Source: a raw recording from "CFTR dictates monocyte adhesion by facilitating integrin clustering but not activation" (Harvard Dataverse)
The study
The authors ask what part the ion channel CFTR, mutated in cystic fibrosis, plays in monocyte adhesion through integrins. The flow-chamber recordings cover three experiment days, with or without the chemokine CCL2 and with 0, 10 or 50 µM CFTR inhibitor.

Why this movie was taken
It is one of many fields recorded to compare monocyte behaviour under flow between conditions; it was not chosen for what it shows. Here CCL2 is present and there is no CFTR inhibitor; no addition during the movie is recorded. The paper describes a chamber coated with P-selectin and ICAM-1. The monocytes' source is not recorded (other folders use human blood monocytes). Greyscale is transmitted light with DIC-like relief, not fluorescence; nothing is labelled, so integrins cannot be seen. Dark bands at top or bottom, where present, appear to be channel walls. Flow runs right to left (inferred from motion); shear stress and time since flow began are unknown. One field, 512 x 512 px, about 0.97 µm per pixel (inferred); 30 raw frames, 0.1 s apart (inferred), 0 to 2.9 s. Contrast is fixed, without registration. 'Adherence' names the assay, not each cell's behaviour. Cell density differs between fields.

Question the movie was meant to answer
How do individual monocytes behave at the coated surface under flow with CCL2 and no inhibitor?

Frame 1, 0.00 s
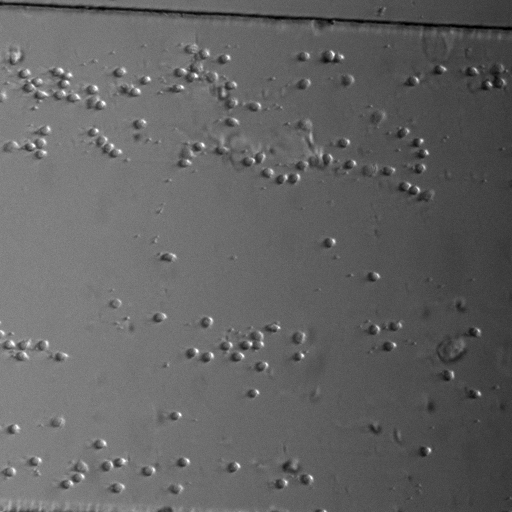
Monocytes here lie on a surface that stands in for inflamed vessel wall. In other work, P-selectin catches flowing monocytes by binding PSGL-1, and these short-lived bonds let the cells tether and roll. CCL2 then signals through its receptor CCR2 to activate integrins such as LFA-1 and Mac-1 and gather them into clusters, and firm integrin bonds to ICAM-1 stop the cell against drag. The study asks whether CFTR supports this integrin step; related work reports that monocytes lacking CFTR still activate integrins but cluster them poorly and so adhere poorly (PMC13685610). With CCL2 present and CFTR uninhibited, this field is meant to show the intact response.

At this moment, roughly 120 monocytes already sit at the coated surface, so capture began before recording. Most are compact and round, roughly 10–13 µm across, with sharp relief at a shared focus, and few look spread or polarized. That fits cells that are rolling or recently arrested; one still frame cannot separate the two. They gather in clusters and strings on either side of a sparser middle. Captured cells may help catch others, or the coating or cell delivery may be uneven. A few blurred bodies probably lie above the focal plane, perhaps in the stream. The larger, textured oval body, about 30 µm long, could be a spread or damaged cell, or debris.

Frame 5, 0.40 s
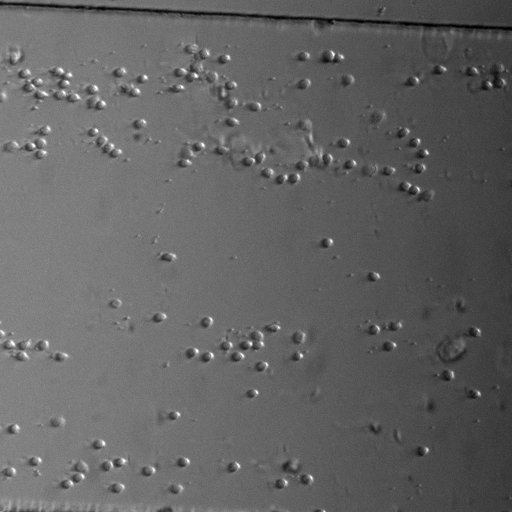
Most captured monocytes are holding their place against the flow, while a minority creep downstream, so the population already divides into arrested and slowly moving cells. Four round cells, including the lone one in the sparse middle, each shift about 2.5–3 µm downstream in 0.4 s, or 6–7 µm/s; four others creep only about 1 µm. That is less than one cell diameter and probably far slower than free flow near the wall. The motion is uneven: one cell in the upper upstream group makes most of its move in the first 0.1 s, and one in the upper downstream group in the last 0.1 s. This fits rolling, in which P-selectin bonds form at the front as they break at the rear and a lost bond lets the cell jerk forward, though rotation cannot be resolved here. The stationary majority, clustered cells included, fit integrin-supported arrest on ICAM-1, but a rolling cell can also pause between bond ruptures, and 0.4 s is too short to tell. These cells stay compact, with no visible spreading.

The blurred bodies I suggested might be in the stream mostly stay put, so they are more likely attached material or debris outside the focal plane.

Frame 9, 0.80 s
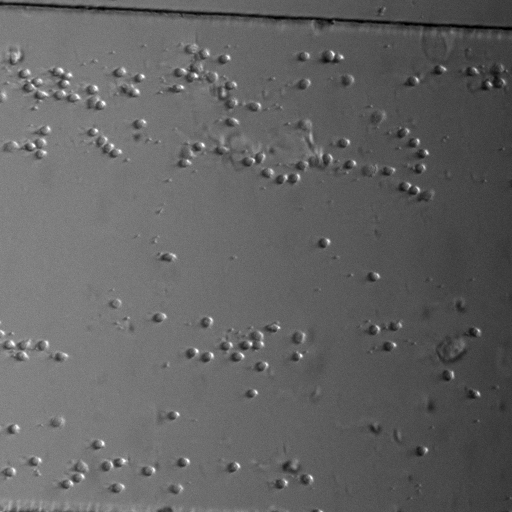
The split between holding and creeping monocytes persists, but the creeping cells now separate: two keep their pace while two slow sharply. The lone cell in the sparse middle advances another 2.6 µm or so downstream in several small increments, about 6.5 µm/s, the same as before. The cell near the upper wall, upstream of a dense cluster, covers a similar distance, more than half of it in one jerk between 0.50 and 0.60 s. By contrast, the roller near the lower wall and the one in the upper upstream group, which matched them earlier, now shift only about 0.6–0.7 µm. Travel at these speeds fits rolling on P-selectin bonds that keep breaking and re-forming. Divergence between cells under much the same flow could mean different bond numbers, or that some cells have begun to engage ICAM-1 through integrins and are slowing; neither can be seen.

Most cells, clustered or single, have now held within a small fraction of 1 µm for 0.8 s. This strengthens the case for firm arrest, though long pauses remain possible. No cell is seen detaching, newly landing or spreading, so attachment and drag are balanced over this interval.

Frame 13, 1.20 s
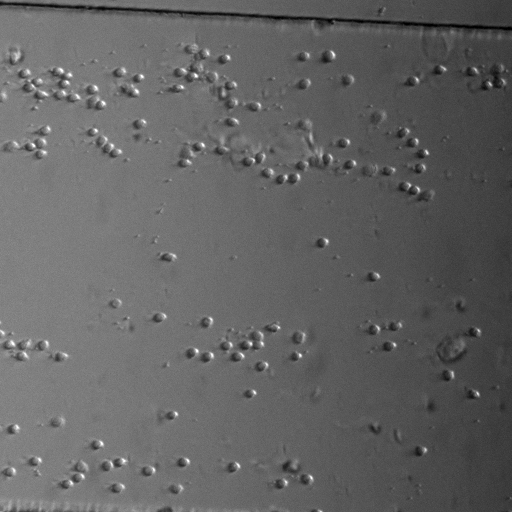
The firmly held majority stays arrested, while the rolling minority keeps inching downstream. The lone cell in the sparse middle advances only about 1.6 µm, or roughly 4 µm/s, slower than before. Several isolated cells in the lower half, and a few beside upper clusters, shift about 1–1.5 µm. Uneven progress is expected when few bonds bear the load, because each rupture or new bond changes the brake; a slower step alone does not show integrins engaging.

One small body that had touched the upstream side of a cell near the upper wall ever since recording began lets go at 0.9 s, while its neighbour holds. Only a faint trace of it remains at 0.9 s and nothing by 1.0 s, so it left within about 0.1 s, far faster than rolling. It is about 8 µm across, smaller than its neighbour, so it was probably a small or damaged cell, or a fragment, whose last tethers ruptured and released it into the stream. I cannot find it downstream, so recapture is unsupported. One such loss leaves the adherent population essentially unchanged, and no cell visibly spreads.

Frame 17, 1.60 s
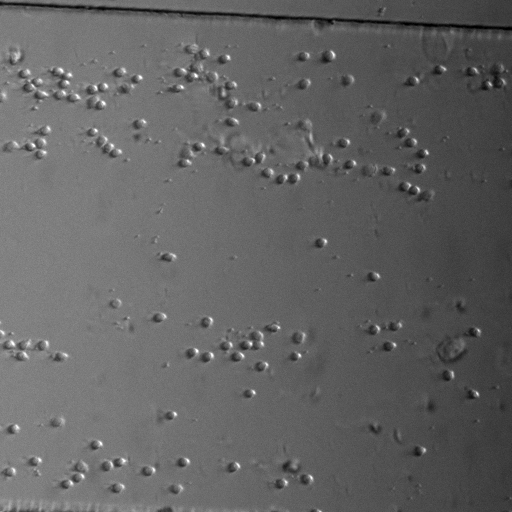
One monocyte breaks free, is carried downstream and is caught again, showing that a cell at the surface is not always firmly arrested. In the upper group it sits against a blurred body until 1.30 s, but it was already creeping there at a little under 2 µm/s, about 2 µm in all, so its hold was leaking before it failed. By 1.50 s it lies about 29 µm downstream beside another captured cell. It is already faint there at 1.40 s, so it travelled at roughly 150–300 µm/s or more, far faster than rolling. Replacement by a different cell is possible but less likely. Its last bonds probably ruptured together, and new tethers formed on the coating or on the neighbouring cell; in other work, leukocytes catch one another through PSGL-1 and L-selectin. It has moved less than 1 µm since, too briefly to call integrin arrest.

This cell's creep sets it apart from the majority, which shows no such loss of grip. The lone middle cell advances only about 1.3 µm, or 3 µm/s, continuing its slowing; more bonds or early ICAM-1 engagement could explain this.

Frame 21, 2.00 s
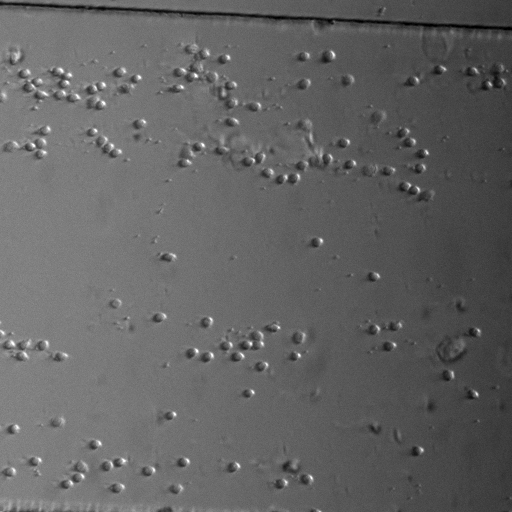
The lone monocyte in the sparse middle speeds up again, so its earlier slowing was not a one-way path to arrest. It advances about 4 µm in 0.4 s, or roughly 10 µm/s, its fastest stretch so far, with half of that in one step between 1.70 and 1.80 s. I therefore withdraw the suggestion that it was settling through early ICAM-1 engagement. Loss of a few load-bearing P-selectin bonds, followed by new ones, would explain the jump and the slower travel after it.

The cell that was apparently recaught in the upper group creeps about 1 µm further downstream, each step shorter on the whole than its first after capture, until it lies close against its neighbour. That fits tethering and brief rolling before it settles, rather than immediate integrin arrest. One cell near the lower wall also moves about 2 µm, and several others about 1 µm. Most remain in place, and no cell clearly detaches, lands or spreads. Even with CCL2 present and CFTR uninhibited, then, a minority still rolls beside a largely stationary population.

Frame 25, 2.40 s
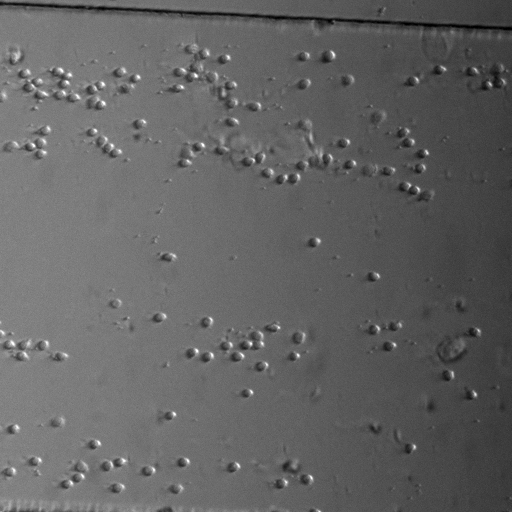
A monocyte near the lower wall rolls quickly, then brakes almost to a stop, within 0.4 s. It travels about 7 µm downstream, the longest roll so far: roughly 3 µm in each of the first two 0.1 s steps, then about 1 µm, then less than 0.5 µm. It also shifts about 2–3 µm sideways, ending beside a faint elongated body stuck to the surface. Braking there suggests that contact or local flow around that body slows it, or that new P-selectin bonds formed off-centre and pulled it across the stream. Because obstruction is plausible, I would not read this stop as CCL2-driven integrin arrest.

The cell recaught in the upper group has now almost stopped, advancing no more than about 0.2 µm in 0.4 s. Capture, a short creep and a hold have thus followed within about a second, but it rests against a neighbour, so obstruction or cell–cell adhesion could hold it as well as ICAM-1. The lone middle cell slows again, advancing about 2.6 µm, near 6.5 µm/s, which supports fluctuating bond number rather than steady progress toward arrest. A few isolated cells creep 1–1.5 µm. The majority holds, and no cell clearly detaches, lands or spreads.

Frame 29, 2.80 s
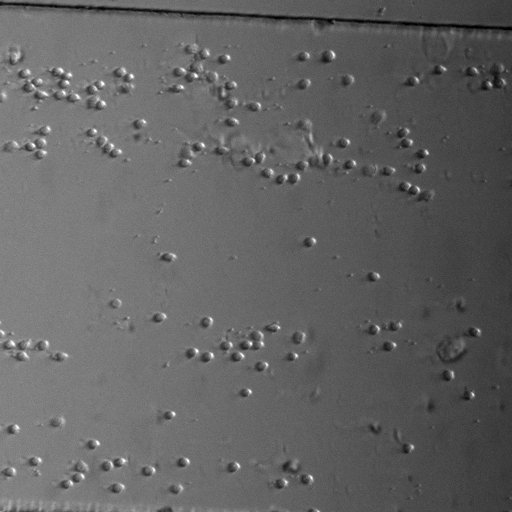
A slow-rolling monocyte in the upper downstream group slips and is held again: its hold fails abruptly rather than gradually. The same cell jerked forward before 0.6 s and has since crept at only 1–2 µm/s or so; it creeps on through 2.50 s, is smeared along the flow at 2.60 s, which suggests it moved during the exposure, and by 2.70 s has stopped about 5 µm downstream against a neighbour. Rupture of its last load-bearing bonds would explain the release. New P-selectin tethers, adhesion to the neighbour or simple obstruction could explain the stop, so this is not evidence of integrin arrest.

The lone middle cell speeds up again, advancing about 4 µm, or nearly 11 µm/s, nearly half of it in the first 0.1 s. The cell that braked beside the elongated body creeps on another 2 µm, so its stop was a pause rather than durable arrest. Several isolated cells elsewhere roll 1–2 µm. Several rollers quicken in the same interval, with the median rising from about 2.5 to 4.5 µm/s, so a small rise in flow may add to chance bond loss; with so few rollers, coincidence is not excluded. Most monocytes hold, consistent with ICAM-1 arrest but not proving it, and none visibly spreads.

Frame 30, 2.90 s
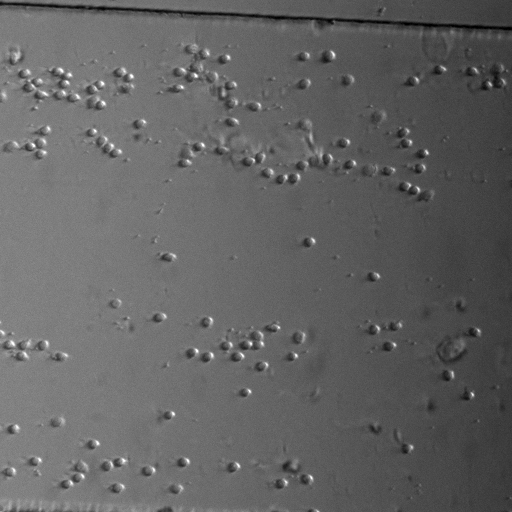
The balance between holding and rolling is unchanged over this last 0.1 s. The lone middle monocyte rolls on by about 1 µm, and the cell beside the elongated body also moves about 1 µm, so neither has arrested. Several other rollers, including one in the upper upstream group and two around the lower clusters, advance about 0.5 µm each. The cell that slipped in the upper downstream group shows almost no further slip, but 0.1 s is too brief to call that firm adhesion.

Over the whole movie, the lone cell has covered roughly 20 µm at about 7 µm/s, speeding up and slowing repeatedly without stopping for good. That fits rolling on a fluctuating number of P-selectin bonds, with CCL2 present but not yet enough integrin engagement to hold it. Most monocytes ended within about 0.1 µm of where they began, a sharp contrast with the rollers that is consistent with integrin–ICAM-1 arrest. Without integrin labelling or blocking, this movie cannot show that integrins hold them or that CFTR contributes.

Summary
Monocytes appear to be held on this surface by two kinds of adhesion. In other work, P-selectin bonds tether cells and let them roll, and CCL2 then activates and clusters integrins for firm ICAM-1 binding. Here roughly 120 captured cells were present at 0 s, and most ended within about 0.1 µm of where they began. Nine cells crept roughly 6–20 µm downstream, in jerks and pauses. The lone middle cell covered about 20 µm at a mean of 7 µm/s, slowing (0.8–1.6 s) and speeding up (1.6–2.0 s, 2.4–2.8 s) repeatedly, as expected if a few bonds carry the load.

Sudden releases also occurred. A small body that had held since the start left its neighbour at 0.9 s. Another cell, already creeping, apparently broke free and was held again about 29 µm downstream between 1.3 and 1.5 s; it crept about 2 µm more, then nearly stopped from 2.0 s on. A cell near the lower wall rolled quickly, then braked, by 2.4 s. The slip near 2.6 s came from a cell that had been rolling slowly. Clear spreading was not seen.

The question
With CCL2 and no inhibitor, most monocytes hold still, a minority (about 8%) roll slowly and unevenly, and a few slip or let go. The movie answers this partly. Frames at 0, 0.8, 1.6, 2.4 and 2.9 s show the split clearly, while 1.3–1.5 s and 2.5–2.7 s show abrupt loss and return of hold. Three seconds cannot separate durable arrest from long pauses. One cell was apparently followed from recapture through creep to a hold, but beside a neighbour and for only 0.9 s. The still cells fit integrin–ICAM-1 adhesion, but integrins are unlabelled. Among sister fields from the same day, about 5–6% of cells moved more than 3 µm in two other CCL2 fields, against about 24% and 35% in two without CCL2. That fits CCL2 promoting arrest, though flow was not measured. One field with 50 µM inhibitor held just as well (about 2% moving), so these few fields do not show a CFTR contribution. P-selectin alone can also activate integrins locally in neutrophils within a second (PMC9692129), so arrest need not depend wholly on CCL2.

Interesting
1. Moving cells often come to rest beside something: another monocyte (1.5 s, 2.7 s) or the elongated body (2.4 s). This could mean cell–cell adhesion, obstruction or slower local flow. The stops are clear but few, and the cause is uncertain; the cell beside the elongated body soon crept on. Blocking PSGL-1 or L-selectin, or adding inert beads as obstacles, would separate these.

2. Rollers are more isolated than held cells here, with a median of about 25 µm to the nearest neighbour against 16 µm. Neighbours may shield one another from drag, or patches of denser ligand may both gather and hold cells. The difference did not recur clearly in a denser CCL2 field or in the fields without CCL2, so I am unsure it is general. Tracking many fields against neighbour distance, with fluorescent ligand mapping, would test it.

3. Captured cells are sparse mid-channel and denser in bands on either side. Of two other CCL2 fields, one was densest in the middle and the other thinned from one side to the other, so uneven coating or uneven delivery is likelier than a fixed effect of lower shear near the walls. Coating imaging and velocity mapping with tracer beads would distinguish the causes.

